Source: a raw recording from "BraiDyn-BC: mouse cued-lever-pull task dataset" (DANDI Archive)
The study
25 water-restricted, head-fixed mice trained over 15 sessions to pull a lever with the right forelimb within 1 s of a tone and hold it for water, during wide-field cortical imaging. The collection was made to relate cortex-wide activity to movement and to behavioural change during learning.

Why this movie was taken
Training day 1, awake male VG1-GC#105 (VGluT1-Cre::Ai162, 125 days). GCaMP6s in excitatory neurons, through intact skull, reports population calcium, not single cells. Olfactory bulbs top, visual cortex bottom, left hemisphere left. Left panel: blue-excited fluorescence, fixed contrast. Right: blue minus violet dF/F against each pixel's 25th percentile in this clip, -7.0% (black) to +35.2% (white); some blood-flow signal may remain on vessels. A 59.4 s late-session excerpt, 199 frames, 0.3 s each (9 raw frames averaged), so faster events blur. No scale. Tones (0.2 s): missed 3.8, 8.6, 13.4 s; followed by successful pulls 23.8, 38.3, 46.2 s. Water: 24.1, 38.6, 46.5 s. Main rewarded pulls: 24.0-25.7, 38.5-40.1, 46.4-48.3 s; other brief pulls from 15.5 s on. Licks: 4.5-9.8 s, then around most pulls. Not chosen for content; may be uneventful.

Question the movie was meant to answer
Does cortical activity change around tones, pulls, licks, water or other movement, and if so where and when?

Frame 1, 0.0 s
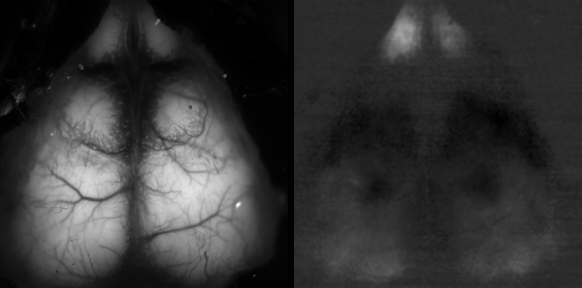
The dorsal cortex of an awake, head-fixed mouse lies under intact skull, with the olfactory bulbs in front, then frontal and motor cortex, the somatosensory areas, and visual cortex at the back. Excitatory neurons carry GCaMP6s, so when many fire together calcium enters and the local signal rises, then decays over about a second. Each spot pools cell bodies, dendrites and axons from thousands of neurons. In other work, licking and forelimb movement engage frontal, motor and somatosensory cortex in both hemispheres, often spreading widely. This excerpt asks whether a day-1 animal shows such responses to tones, pulls, licks and water, and whether a tone alone evokes anything.

At the start, before any tone, lick or pull, the cortex is quiet. Frontal-motor and anterolateral cortex sits at or below its low reference level, as do two roughly mirror-image patches farther back, probably in limb or trunk somatosensory cortex, suggesting that the sensorimotor network is not engaged. Posterior, probably visual, cortex is slightly raised on both sides. The olfactory bulbs are the clear exception, the left stronger than the right; mitral and tufted cells driven by odour or sniffing could explain this, but breathing was not reported and residual blood-flow signal may contribute.

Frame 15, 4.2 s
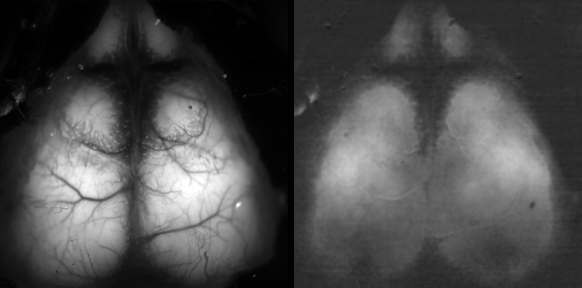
The cortex switches from slow, regional fluctuations to a near-global bilateral activation just after the first tone. Before it, at 0.9-1.2 s, excitatory populations in the two posterior somatosensory patches rise abruptly to about 20%, with visual cortex and, briefly, most other regions joining; by 1.5 s the rise survives mainly in the patches and visual cortex, and frontal and anterolateral cortex dips to its lowest level near 2.1 s. No tone, lick or pull explains this, so it is either spontaneous activity or an unrecorded movement such as a hindlimb or postural shift.

By 3.6 s most of the cortex is low again. Nearly every region except visual cortex has risen in the 3.9 s frame, the first after the tone, and at 4.2 s frontal-motor cortex and especially lateral somatosensory cortex, probably mouth and whisker areas, are strongly active on both sides; posterior visual cortex rises less. The bulbs gain only a few percent, arguing against a change in illumination. Because the first lick contact is recorded only at 4.5 s, tone-evoked arousal or lick preparation probably contributes. The load sensor, averaged over 2 s, doubles from 0.5 to 1.0 at this point and faint vessel edges hint at a small shift, so sound and movement cannot be separated.

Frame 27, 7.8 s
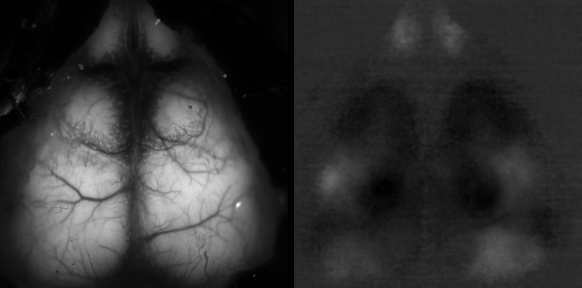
The activation that followed the first tone peaks in the second after licking begins, then collapses in a regional order within about 3 s. Lateral somatosensory cortex, probably mouth and whisker areas, is strongest on both sides at 4.8-5.4 s, more so on the right. Activity then extends back along the lateral edge and into visual cortex by 6.0 s, while anterolateral frontal cortex, highest at 4.5 s, is already falling. The lateral somatosensory populations outlast most of the cortex, remaining active at 7.2 s and only weakly so at 7.8 s.

Licks are reported until 9.8 s, so licking alone does not sustain this state; its onset, arousal or a larger body movement probably drove it. The load sensor falls from 1.0 at 4-6 s to 0.4 at 6-8 s as the cortex quietens, favouring a movement contribution. At 7.8 s, frontal cortex and the paired limb or trunk patches fall below reference, perhaps through reduced firing or imperfect blood-flow correction, while visual cortex rises again on the right only. The bulbs rise to about 10% between 4.8 and 6.0 s, so they share this activation, though much more weakly than lateral cortex.

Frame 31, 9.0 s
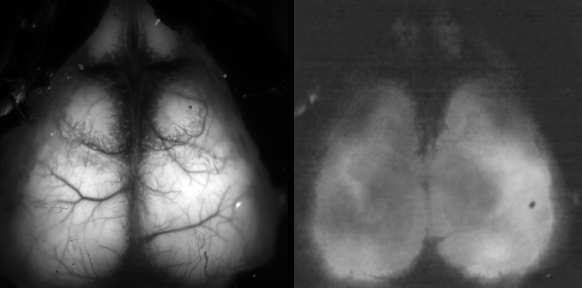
The cortex switches from a quiet trough to a near-global bilateral activation right at the second missed tone (8.6 s). At 8.1-8.4 s the lateral somatosensory and visual populations finish fading and anterolateral frontal cortex reaches its lowest level, although licks continue. By 8.7 s visual, medial posterior and lateral somatosensory cortex have all risen, visual cortex more strongly on the right, while anterolateral frontal cortex and the paired limb or trunk patches lag. At 9.0 s frontal-motor cortex has joined, and right lateral somatosensory and visual cortex are strongest. The bulbs stay near their lowest level so far, arguing against a uniform illumination change.

A second large rise time-locked to a tone, with no pull and licking already under way, strengthens the case for a tone-triggered response over lick onset. Its breadth suggests arousal or a startle-like movement as well as hearing; the load sensor returns from 0.4 to 1.0 in the 2 s that contain the tone, so movement probably contributes, perhaps also to the right-sided bias. The more posterior start differs from the first tone's strongly lateral and frontal response.

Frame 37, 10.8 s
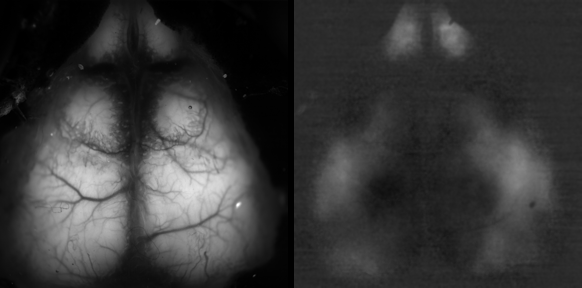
The second tone's activation peaks at about 9.3-9.6 s, then breaks down region by region. The right lateral somatosensory population, probably whisker and mouth cortex, is strongest; its left counterpart reaches its own peak slightly later, at about 9.6 s, and stays weaker. Frontal-motor cortex peaks around the same time, while right visual cortex is already fading by 9.6 s. By 10.5 s medial cortex is near reference, and at 10.8 s mainly the lateral somatosensory strips remain, with weaker lateral visual activity.

The same lateral regions outlasted the first response, suggesting that whisker or facial movement keeps feeding them after a brief global drive ends. Licking stops at 9.8 s, so its end may contribute, but GCaMP6s decay also prolongs the signal. The load sensor drops from 1.0 to 0.3 after 10 s, consistent with body movement subsiding.

The olfactory bulbs instead rise from 9.3 s and stay high while cortex falls. Increased sniffing after the tone could explain this, though delayed blood flow remains possible.

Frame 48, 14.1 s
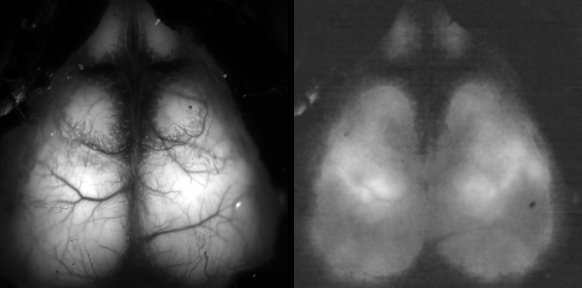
The cortex sinks into its quiet trough in sequence, then the third missed tone (13.4 s) is followed by another near-global activation. Anterolateral frontal cortex is lowest at 11.4 s, the paired limb or trunk patches around 11.7-12.0 s, and visual cortex around 12.6 s, while the bulbs fade later than most of the cortex. Medial frontal-motor cortex starts to recover by 12.6-12.9 s, before the tone, but slips back by 13.2 s, so this looks like a small spontaneous fluctuation rather than the start of the response.

At 13.5 s, just after the tone, activity is broad but modest. By 14.1 s the paired patches, previously among the most silent, are the strongest, more on the left, and continuous with lateral somatosensory cortex; raw fluorescence brightens there too. No pull is recorded, so none is needed for this state, but a short lick bout (13.7-13.9 s) begins while the rise is under way, and the load sensor climbs from 0.8 to 1.6 between 12-14 and 14-16 s. Limb or trunk input from a postural movement therefore probably adds to tone-evoked arousal and mouth movement. The bulbs rise again, perhaps with sniffing.

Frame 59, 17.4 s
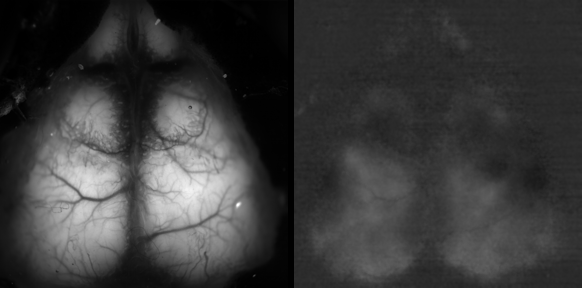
The cortex moves from the bilateral activation after the tone into a left-biased limb-region response, then falls quiet. At 14.7 s anterolateral frontal and lateral somatosensory populations surge, slightly stronger on the right, while medial and visual cortex drop, so this is no longer a uniform arousal-like rise. A lick bout at 14.6-14.9 s coincides with it, which fits mouth-related motor and somatosensory drive. The left limb patch stays high throughout. By 15.3 s the hemispheres are closer to balanced. At 15.6-16.2 s left somatosensory cortex, probably including forelimb cortex, dominates as right lateral and frontal activity fades.

Brief pulls occur at 15.5 and 16.7 s, and the right forelimb is represented mainly in the left hemisphere, so paw movement and touch probably contribute to this bias; left forelimb-region activity is already high at 15.3 s, so preparation or postural movement must contribute too. Visual cortex also rises late, and the bulbs peak around 15.9 s, perhaps with sniffing.

By 17.4 s only weak limb-region and visual activity remains, with frontal and lateral cortex lowest. Lateral cortex therefore does not always outlast the rest, as it did after the first two tones. Body load falls from 1.6 at 14-16 s to 0.8 at 16-18 s, so movement is subsiding.

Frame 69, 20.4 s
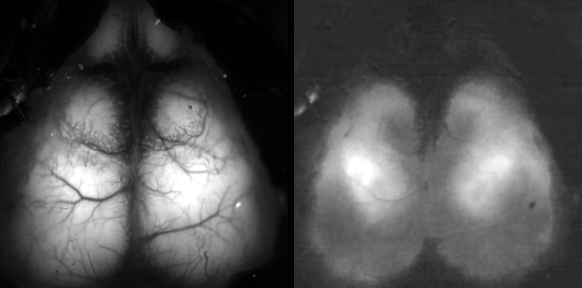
The cortex produces its strongest probable forelimb-region activation so far without any tone, so sound is not required for a large, bilateral response. As the previous activity fades, a population on the right side of visual cortex stays active at 18.0-18.3 s. Medial frontal-motor cortex then rises slowly on both sides by 18.9 s and is joined by lateral strips at 19.5 s, while the paired limb or trunk patches and visual cortex remain low. At 19.8 s, when the mouse briefly pulls the lever, activity spreads across the front and sides; licks follow at 19.9-20.2 s. By 20.4 s both limb patches surge, the left strongest at its front-outer part, probably forelimb cortex, at about 35%; raw fluorescence brightens there too.

This order fits motor preparation up to about 0.9 s before an uncued pull, followed by movement and touch feedback. In other work, motor and limb cortex also changes before self-initiated lever pulls (PMC9671502). The right-paw pull can explain the left bias, but the nearly equal right patch and a high body load (1.5 at 20-22 s) suggest broader body movement. The bulbs dip from 18.0 s and return only to about reference, so they do not share the surge.

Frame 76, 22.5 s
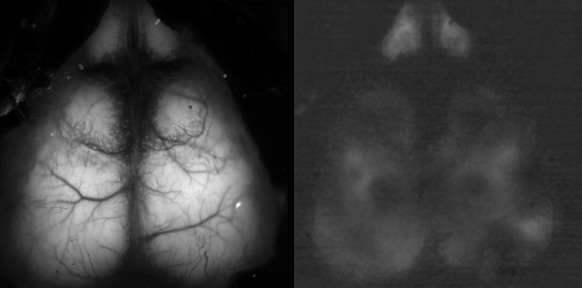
The limb-region activation switches sides, then collapses into a quiet trough before the 23.8 s tone. The left forelimb-like population peaks first; its right counterpart catches up by 20.7 s and dominates at 21.0 s. The pull at 19.8 s and the licks have already ended by then and no tone is given, so this probably reflects left-paw or whole-body movement and touch feedback following the right-paw pull; the load sensor is high, 1.5 at 20-22 s.

As frontal activity falls, a posterolateral population becomes active on the right at 21.0 s and on both sides by 21.6 s, and a right-sided remnant persists at 22.5 s. It may lie in lateral visual or neighbouring auditory cortex, perhaps driven by self-generated sensation. The centres of the paired limb or trunk patches fall below their rims by 21.9 s, so neighbouring body-map populations quieten at different rates. Most cortex dims sharply by 22.2 s, fast for GCaMP6s decay, so imperfect blood-flow correction may contribute.

The bulbs rise from 20.7 s and peak around 21.6-21.9 s. This repeated lag behind cortex fits later sniffing or delayed blood flow. Body load drops to 0.3 at 22-24 s, so movement is ending.

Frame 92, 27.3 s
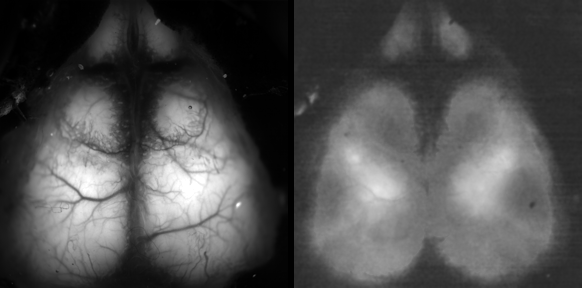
The cortex goes from a shallow trough into its first rewarded pull, and then stays active well beyond it. At 23.4 s most regions, bulbs included, lie close to reference, only slightly below it and not as low as around 11.7 s. By 24.0 s, just after the tone, the rise is broad but modest, while the bulbs are still low. Tone, pull and water fall within 0.3 s, so their contributions cannot be separated.

At 24.9 s frontal cortex and lateral somatosensory cortex, probably mouth and whisker areas, are active on both sides, consistent with the recorded licking. The forelimb-like region is clearly stronger on the right (about 27% against 17%), opposite to what a right-paw pull alone predicts, so left-paw bracing or postural movement probably contributes. Visual cortex lags.

By 25.8 s frontal activity has eased, but the inner limb patches have strengthened. Frontal and visual cortex rise again at 26.4 s, together with a second, brief pull (26.3-26.7 s) and more licks (26.4-26.7 s); at 27.3 s, after these end, the left limb response extends toward probable forelimb cortex. Continued body movement probably sustains this: the load sensor stays above average, 1.4 and then 1.2. The bulbs recover late again.

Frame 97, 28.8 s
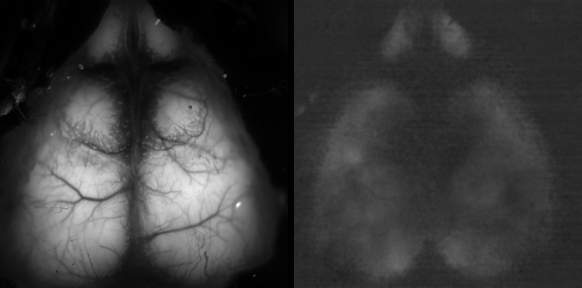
The cortex shuts down the limb-dominated activation that outlasted the first rewarded pull, and nears its quiet trough within about 1.2 s. At 27.6 s both limb patches are still strong, and the left focus at probable forelimb cortex stands out. Anterolateral frontal cortex, perhaps mouth-related motor areas, climbs to its own peak at 27.9 s while the limb patches start to fall, although no licks are recorded then. Medial frontal cortex is among the first to dim, and by 28.5 s the decline is nearly global.

Just lateral to the limb patches, probable whisker (barrel) cortex stays comparatively low, most clearly on the right, so body or paw input fits this episode better than strong whisking. The load sensor falls from 1.2 at 26-28 s to 0.3 at 28-30 s, so movement stops as the cortex quietens; the slower part of the fall is consistent with GCaMP6s decay.

At 28.8 s weak activity remains in the anterolateral strips, the left forelimb-like focus and posteromedial visual cortex. The bulbs outlast most of the cortex again, which leaves sniffing and delayed blood flow both possible.

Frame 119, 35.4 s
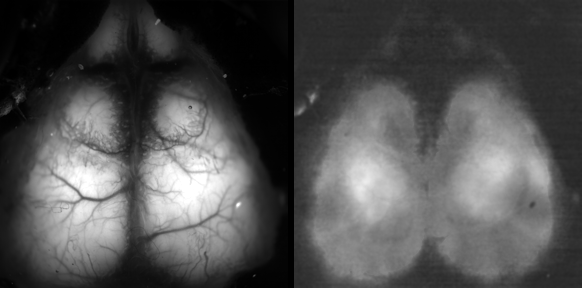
The cortex runs through one full activation cycle and starts a second, both without a tone but each with a recorded lever pull and licks (30.7-31.1 s; 34.6 s with licks at 34.7-35.1 s). Self-initiated action is therefore enough to produce bursts like those that followed the missed tones, which makes movement a likely part of those too.

At 30.0-30.3 s the limb patches and bulbs lie below reference, while anterolateral frontal cortex is already rising on both sides, before the pull. By 30.9 s frontal, lateral and forelimb-like populations rise together, and by 32.1 s the limb patches dominate, again fitting motor preparation followed by touch feedback. At 33.3 s frontal cortex has faded, but the limb patches persist and a right posterolateral focus is strongest. The pull and licks ended about 2 s earlier, yet body load at 32-34 s is the highest so far (2.0), so whole-body movement probably sustains the limb areas. The focus resembles the late 21.0 s response, so self-generated sound or other sensation is possible.

Nearly everything falls by 34.2 s, then both limb patches surge by 35.4 s after the brief pull, the left slightly more strongly, as right-paw use predicts. The bulbs stay low at 30.9 s, are high at 32.1-33.3 s, and are again near reference at 35.4 s, repeating their lag.

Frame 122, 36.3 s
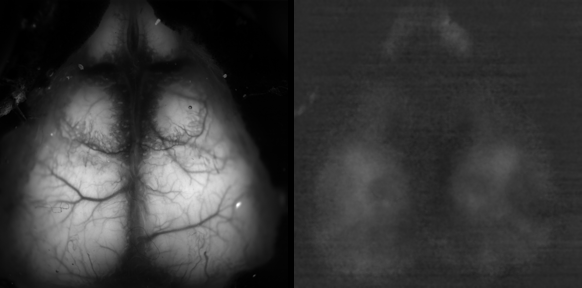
The cortex completes the limb-dominated burst that followed the 34.6 s pull and falls back almost everywhere within about 0.6 s. At 35.7 s the limb patches are still strong, the left more than the right, and as they fall activity concentrates at their front-outer parts, probably forelimb cortex. Visual cortex reaches its peak at 35.7 s, again just later than the limb regions, which fits sensation or arousal following movement.

By 36.0 s the decline is general. The inner part of each limb patch, probably hindlimb or trunk cortex, falls below its surround, most clearly on the left, while the forelimb-like foci persist weakly to 36.3 s. The paws' representations therefore outlast those of the body, as around 21.9 s. Licks ended at 35.1 s and body load drops from 0.7 to 0.1 after 36 s, so the animal has become still. So steep a fall is hard to explain by GCaMP6s decay alone, so residual blood-flow signal may contribute.

The bulbs rise at 35.7 s and remain visible as cortex darkens, now stronger on the right; sniffing or delayed blood flow remain possible.

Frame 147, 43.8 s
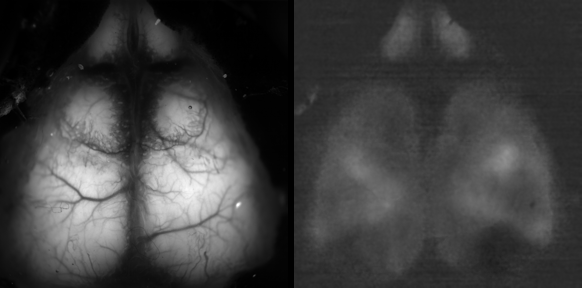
The cortex runs its frontal-then-limb sequence through the second rewarded pull, then starts a weaker cycle with an uncued pull. At 37.5 s somatosensory populations lie below reference, while anterolateral frontal cortex is already slightly active; it reaches about 8% by 37.8-38.1 s, so the frontal rise begins before the 38.3 s tone and cannot be a response to it. At 38.7 s, early in the pull, frontal and lateral cortex lead on both sides; by 40.2 s, as it ends, both limb patches dominate. The left response is stronger, unlike at 24.9 s, but at the inner part of the patch, probably hindlimb or trunk; the forelimb-like parts are about equal. Bracing or body movement therefore probably adds to right-paw touch and movement.

By 41.4 s the activation has collapsed, so this time it does not long outlast the pull. Frontal, lateral and forelimb-like cortex rises again at 42.6 s, with a pull (42.5-42.9 s) and licks, while visual cortex stays low. The limb regions peak by 43.5 s, and at 43.8 s fading forelimb-like foci remain, stronger on the right, probably with left-paw or postural movement. The bulbs lag in both cycles, again leaving sniffing or blood flow possible.

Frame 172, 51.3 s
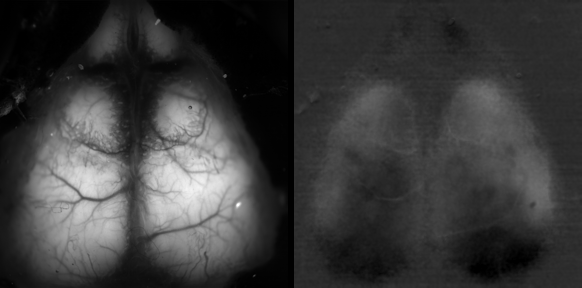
The cortex repeats its frontal-then-limb sequence through the third rewarded pull, then starts another cycle with an uncued pull. After a near-global trough at 45.6 s, anterolateral frontal cortex has risen on both sides at 45.9 s, just before the 46.2 s tone and the main pull (46.4 s), while limb and visual populations stay well below reference. As before the second rewarded pull, this suggests preparation or a spontaneous fluctuation that precedes the tone, since no licks are recorded until 46.4 s.

By 47.4 s, mid-pull, both limb patches and the lateral somatosensory strips are strong. While the lever is held, anterolateral frontal cortex returns to about reference by 48.0 s and the inner limb patches keep growing, so holding engages body-sensory cortex more than frontal cortex. At 48.9 s, during a second brief pull (48.8-49.0 s), the right limb patch is larger and stronger than the left, so a right-paw pull alone again fails to explain it; bracing, left-paw or postural movement probably adds, and body load is high (1.8 at 48-50 s). Bright midline vessels indicate residual blood-flow signal or displacement.

Activity collapses by 50.1-50.7 s. At 51.3 s, as the next pull begins, frontal and lateral cortex rise again, the right more, with visual cortex silent. The bulbs, moderately raised at 47.4-48.9 s, are back near reference, repeating their lag.

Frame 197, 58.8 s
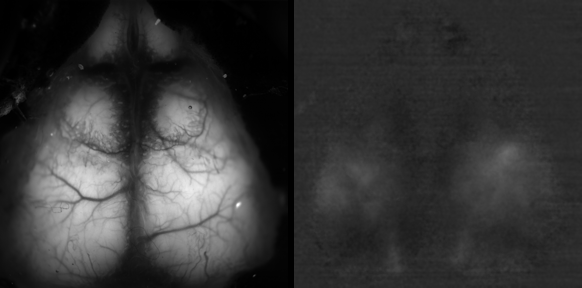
The cortex cycles through three limb-dominated bursts in about 7 s with no tone or water. Each comes with a recorded pull and licks (pulls 51.3-51.9, 54.1-54.4, 57.1-57.7 s), so uncued lever use is enough to drive them. The frontal-lateral activity at 51.3 s gives way by 52.5 s to strong activation of both limb patches, concentrated on the left at probable forelimb cortex. After a near-global trough at 53.7 s, deepest in anterolateral frontal cortex, the patches surge again and peak at 54.9 s, strongest at the left forelimb-like focus, as right-paw use predicts; by 55.2 s the inner patch on the right outlasts its partner. Visual cortex is lowest in the 56.7 s trough; by 57.6 s limb, frontal and lateral populations are active together.

These bursts reach roughly 25%, less than the earlier peaks. Body load rises from 0.3 to 0.9 and 1.3 across the first two, so paw and postural movement with touch feedback probably drives them, and an intrinsic slow rhythm that helps time the pulls cannot be excluded. The bulbs follow the first two bursts late, at 52.8 and 55.5 s, and the third only weakly, at 58.2 s.

At 58.8 s only weak forelimb-like foci, strongest on the right, and paired posteromedial strips, perhaps retrosplenial or medial visual cortex, remain.

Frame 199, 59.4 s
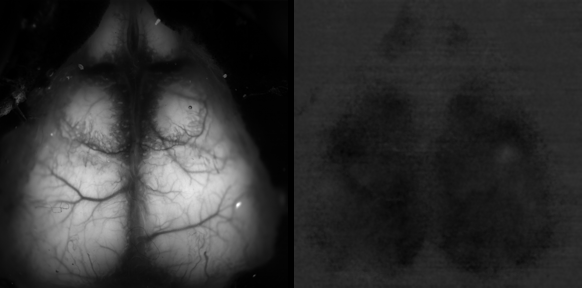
The cortex drops from the last weak limb response into another near-global trough within about 0.6 s. Anterolateral frontal cortex falls below reference first, on both sides by 59.1 s, while the limb patches are still fading and the rear of visual cortex is slightly raised. By 59.4 s these have gone too, along with the posteromedial strips, and mainly a small right forelimb-like focus remains, faintly above its surround. The paw representation again outlasts its surroundings, perhaps through lingering left-paw input or simply slow GCaMP6s decay from a higher starting level.

A widespread pause in excitatory firing as movement ends probably contributes. Blood volume often rises after a burst in other work, and the extra absorption, if incompletely corrected, could push the signal lower still.

The bulbs are already below reference by 58.8 s, after only a weak late rise, so the size of their delayed response varies from burst to burst. The clip ends with no tone or water since the third trial; the mouse has kept pulling and licking on its own, and bursts and troughs still alternate.

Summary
Excitatory neurons across the dorsal cortex of this awake mouse alternate between quiet troughs and broad, bilateral bursts lasting one to several seconds. GCaMP6s pools thousands of neurons per spot and decays slowly, so it shows regional order but not spikes. After the missed tones at 3.8 and 8.6 s, lateral somatosensory cortex, probably mouth and whisker areas, dominated and outlasted most regions (10.8 s). After the third tone, activity shifted to paired limb or trunk areas (14.1 s), with a left bias near the first brief pulls (15.6-16.2 s). From 19.8 s on, every burst came with a recorded lever pull and licks, cued (24.0, 38.5, 46.4 s) or uncued (19.8, 30.7, 34.6, 42.5, 51.3, 54.1, 57.1 s). Frontal cortex often rose first, sometimes before the pull or even the tone (19.2, 30.3, 37.8, 45.9 s), and both limb areas followed, as expected if motor preparation precedes touch feedback. Troughs were nearly cortex-wide (11.7, 45.6, 53.7, 59.4 s), probably reflecting less firing plus incompletely corrected blood volume.

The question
Largely answered for movement, partly for the rest. Cortical activity rises by about 10-14% within a second of all six tones, mainly in frontal, lateral somatosensory and limb cortex on both sides. Uncued pulls produce similar bursts (20.4, 30.9, 54.9 s), so neither sound nor water is required. The missed tones are not pure sound: licks follow the first and third, continue through the second, and body load rises around each. In other clips of this dataset, missed tones in nearly still mice gave no consistent rise, which points to movement or engagement rather than hearing alone. Licking alone does not sustain activity: cortex fell by 7.8 s while licks continued and body load dropped. Tone, pull and water fall within 0.4 s, so their contributions cannot be separated. Across the clip, mean cortical activity follows the load sensor (correlation 0.72 in 2 s bins), most closely in limb and retrosplenial cortex. One day-1 clip cannot show learning.

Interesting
1. The right limb area often matches or exceeds the left (24.9, 48.9 s), although the right paw pulls; the left leads at other pulls (20.4, 54.9 s). Bracing or left-paw movement could explain this, and one-handed tasks are known to engage both hemispheres in rodents (PMC13104950). The pattern is clear, the cause uncertain; track all limbs on video, or locally anaesthetise the left paw.

2. Forelimb-like foci outlast the inner limb or trunk areas as some bursts end (22.5, 36.3, 58.8 s), but not all (17.4, 33.6 s). Paw contact may persist after the body stills, or these foci may simply decay from higher peaks. Moderate to low confidence in the pattern; map the areas with touch stimulation and compare deconvolved signals with paw contact.

3. The olfactory bulbs usually follow cortex, by about 0.6 s on average, and can outlast it (10.8, 22.5 s), though only weakly at 58.2 s. Sniffing after arousal or delayed blood flow could explain this. Low confidence in a neural cause; record respiration, examine the violet channel, and image a GFP control mouse. A baseline taken from this clip alone also limits comparison of absolute levels between regions.

